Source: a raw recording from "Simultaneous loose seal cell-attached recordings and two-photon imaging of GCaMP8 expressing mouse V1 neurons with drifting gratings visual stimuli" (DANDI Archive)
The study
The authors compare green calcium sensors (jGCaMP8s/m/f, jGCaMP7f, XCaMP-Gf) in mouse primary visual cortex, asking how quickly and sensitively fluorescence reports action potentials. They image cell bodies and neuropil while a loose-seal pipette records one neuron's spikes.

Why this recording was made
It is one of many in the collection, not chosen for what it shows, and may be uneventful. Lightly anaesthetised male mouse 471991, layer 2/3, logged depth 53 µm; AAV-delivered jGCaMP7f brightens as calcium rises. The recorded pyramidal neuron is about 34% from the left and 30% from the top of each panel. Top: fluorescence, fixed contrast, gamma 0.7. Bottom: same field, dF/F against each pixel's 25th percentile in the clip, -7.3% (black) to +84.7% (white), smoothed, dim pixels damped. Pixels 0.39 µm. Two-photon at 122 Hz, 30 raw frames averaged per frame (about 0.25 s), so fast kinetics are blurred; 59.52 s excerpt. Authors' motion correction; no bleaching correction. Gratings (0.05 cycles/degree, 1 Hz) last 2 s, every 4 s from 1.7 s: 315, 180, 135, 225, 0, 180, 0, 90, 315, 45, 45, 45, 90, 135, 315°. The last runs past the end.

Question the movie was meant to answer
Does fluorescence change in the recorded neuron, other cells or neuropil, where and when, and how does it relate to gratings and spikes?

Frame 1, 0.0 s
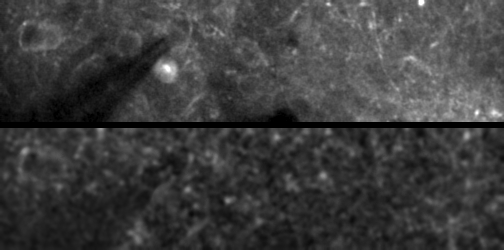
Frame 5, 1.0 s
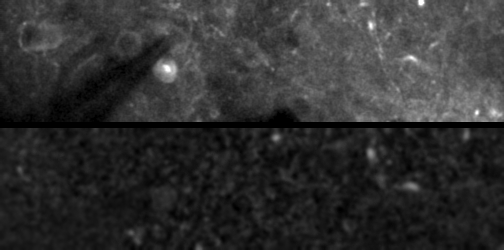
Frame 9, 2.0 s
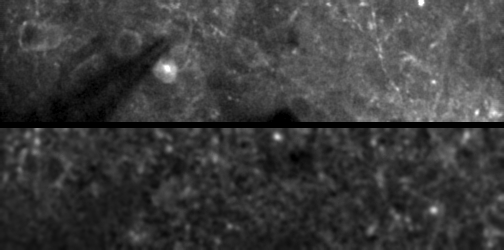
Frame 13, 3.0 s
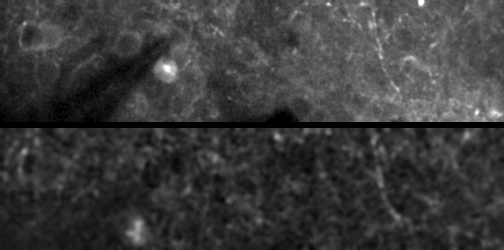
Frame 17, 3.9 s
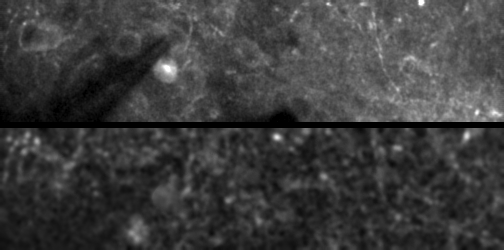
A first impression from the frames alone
Calcium gain of the recorded neuron seems to rise through the clip while the neighbouring soma fades. From the notes' approximate counts, three spikes at 6.1-6.3 s give no clear somatic rise and four at 7.1 s give about 40%. Later, two at 23.1 s go with about 80%, three at 24.9 s with nearly 40%, and four at 26.4 s with about 65%. The soma beside the pipette loses responses and baseline, and the soma active at 54-56 s was absent to the first 135°. One slow shift of focus or of the pipette-tethered tissue could bring some cells into the plane and take others out. Biological rivals are summation of leftover calcium, a spike-history effect, or a change of state. Either way, the spike-to-fluorescence ratio may not be constant within one minute. Five spikes at 19.4-19.6 s giving only about 50% do not fit a simple trend.

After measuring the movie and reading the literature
One oversized calcium flash, rising gain unproven
One of eight calcium flashes in the recorded neuron was far bigger than its listed two spikes would predict, which made the response look as if it grew through the minute; a slow growth is not established by so few events, and an undercounted burst is the likeliest but untested cause.

The decisive tests could not be run: neither exact spike times, the pipette voltage, the 122 Hz trace nor a z-stack was available. What follows is what the averaged movie shows.

A neuron's calcium signal grows with its spikes, and with jGCaMP7f it grows faster than in proportion. The first reader saw larger flashes later on and suspected a rising signal per spike, perhaps from a shift of focus.

The flashes are real and lie in the recorded soma and its dendrite. For 3, 4, 2, 5, 2, 2, 3 and 4 listed spikes the corrected rises are 6, 24, 0, 34, 9, 64, 18 and 42%. One event of eight, at 23.1 s, is far out of line, and its neighbours at 22.1 and 24.9 s are not. Without it, rise follows count (rho 0.84 against 0.37), although I chose it after seeing the data. Freeing that one event lifts a fixed-kernel fit from R2 0.39 to 0.86; a time-dependent gain lifts it to 0.46.

The likeliest cause of the outlier is missed or merged spikes. Its size matches about six spikes on this cell's own curve, and the same-mouse cell gives only 5-15% for two spikes. The record says counts are approximate. The cause is inferred. I had also read its two-frame peak as a long burst, but one short burst late enough in a frame gives the same shape.

Several results point the other way. Without the outlier, a time gain still lowers AIC (211 to 182), residuals turn from negative to positive after about 22 s, and the slope stays positive whichever event is removed. Permutation gives p=0.21 to 0.30, and miscounts of one spike bring the slope range to zero. A modest gain change is therefore not excluded.

Focus shift finds little support. Images register within 0.05 px, the recorded soma does not brighten at rest, and the four strongest response maps correlate 0.90-0.97. The neighbouring soma's baseline does fall more than the field, and a small axial shift was not calibrated.

Of two other movies with enough events, neither shows rising gain: the same-mouse cell is flat over 14 groups and the jGCaMP8s cell falls slightly over 12.

The nearest paper opened, PMC8060029, already reports response variability beyond photon noise in cell-attached V1 recordings, and jGCaMP7f supralinearity is in PMC12045362 and the source paper. Nothing new is established: one unexplained event in one cell.

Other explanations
1. Slow gain or state change (about 15%).
For: the AIC and residual trend above.
Against: permutation p=0.21-0.30, 24.9 s is low, same-mouse cell shows none.

2. Slow focus or tissue shift (about 7%).
For: neighbour soma baseline falls more than the field.
Against: block shifts at most 0.05 px, recorded-soma patch correlation 0.98-0.99, quiet brightness 251, 242, 260, 248, 238, 238, 247, not rising. dF maps at 7.1, 19.5, 23.1, 26.4 s correlate 0.90-0.97. The NW/SE ratio varies 1.23-1.48 among those four, and 1.03 at the weaker 24.9 s; 24.9 s maps correlate 0.80-0.86 with those four and 6.2 s is too weak. Sensitivity to a small axial shift was not calibrated.

3. Real extra calcium in one event, such as a plateau (about 9%).
For: amplitude. Against: nothing decisive; needs voltage.

4. Leftover calcium (about 4% as sole cause).
Against: corrected fluorescence was only 2.5% up before 23.1 s; 24.9 s started at 8.9% and gave 18%. Sensor or calcium memory below detection is not excluded.

5. Neuropil contamination: halves the 6.1-6.3 s rise (12 to 6%), barely changes 23.1 s (68 to 64%).

6. Neighbour fade as ordinary loss of activity: inferred, untested.

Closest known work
Nearest: PMC8060029 (opened, passages). Same: cell-attached recording with imaging in mouse V1 layer 2/3, with 1-AP response variability beyond photon noise in most neurons. Differs: GCaMP6; no claim of a gain rising through a minute.

PMC10060165 (opened, passages): same dataset, jGCaMP7f response against AP count. Differs: averages across cells.

PMC12045362 (opened, passages): jGCaMP7f paired spikes supralinear, 1.9-fold at 10 ms, 1.1-fold at 100 ms. Differs: boutons in slices.

PMC7318612 (not opened, search abstract only): z-motion artefacts in two-photon imaging; bears on the focus rival.

Left as new: nothing established; only one unexplained event in one cell.

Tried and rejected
- Two-frame peak as proof of a longer burst: withdrawn after the phase sweep.
- Monotonic gain: positive but not significant by permutation; preferred by AIC, which ignores residual autocorrelation.
- Kernel fits: the power fit with one free event reached parameter bounds; the power fits without 23.1 s reached the upper lag bound region, 0.2 s, so spike and frame times may be offset or counts grouped loosely.
- Focus: registration, patch correlation, resting brightness, dF maps; no positive control.
- First run on other movies crashed, rerun; rec_15971984 ROI has 0.6% saturated pixels, so its largest rises may be low.
- Processing: 30-frame averaging can split or dilute a peak by its phase in the frame, rounded group times hide intervals, and thresholding can miscount; these could produce part of the scatter. The excerpt starts at raw frame 9785, so only about half a minute with 9 groups is seen. No z-projection is involved.

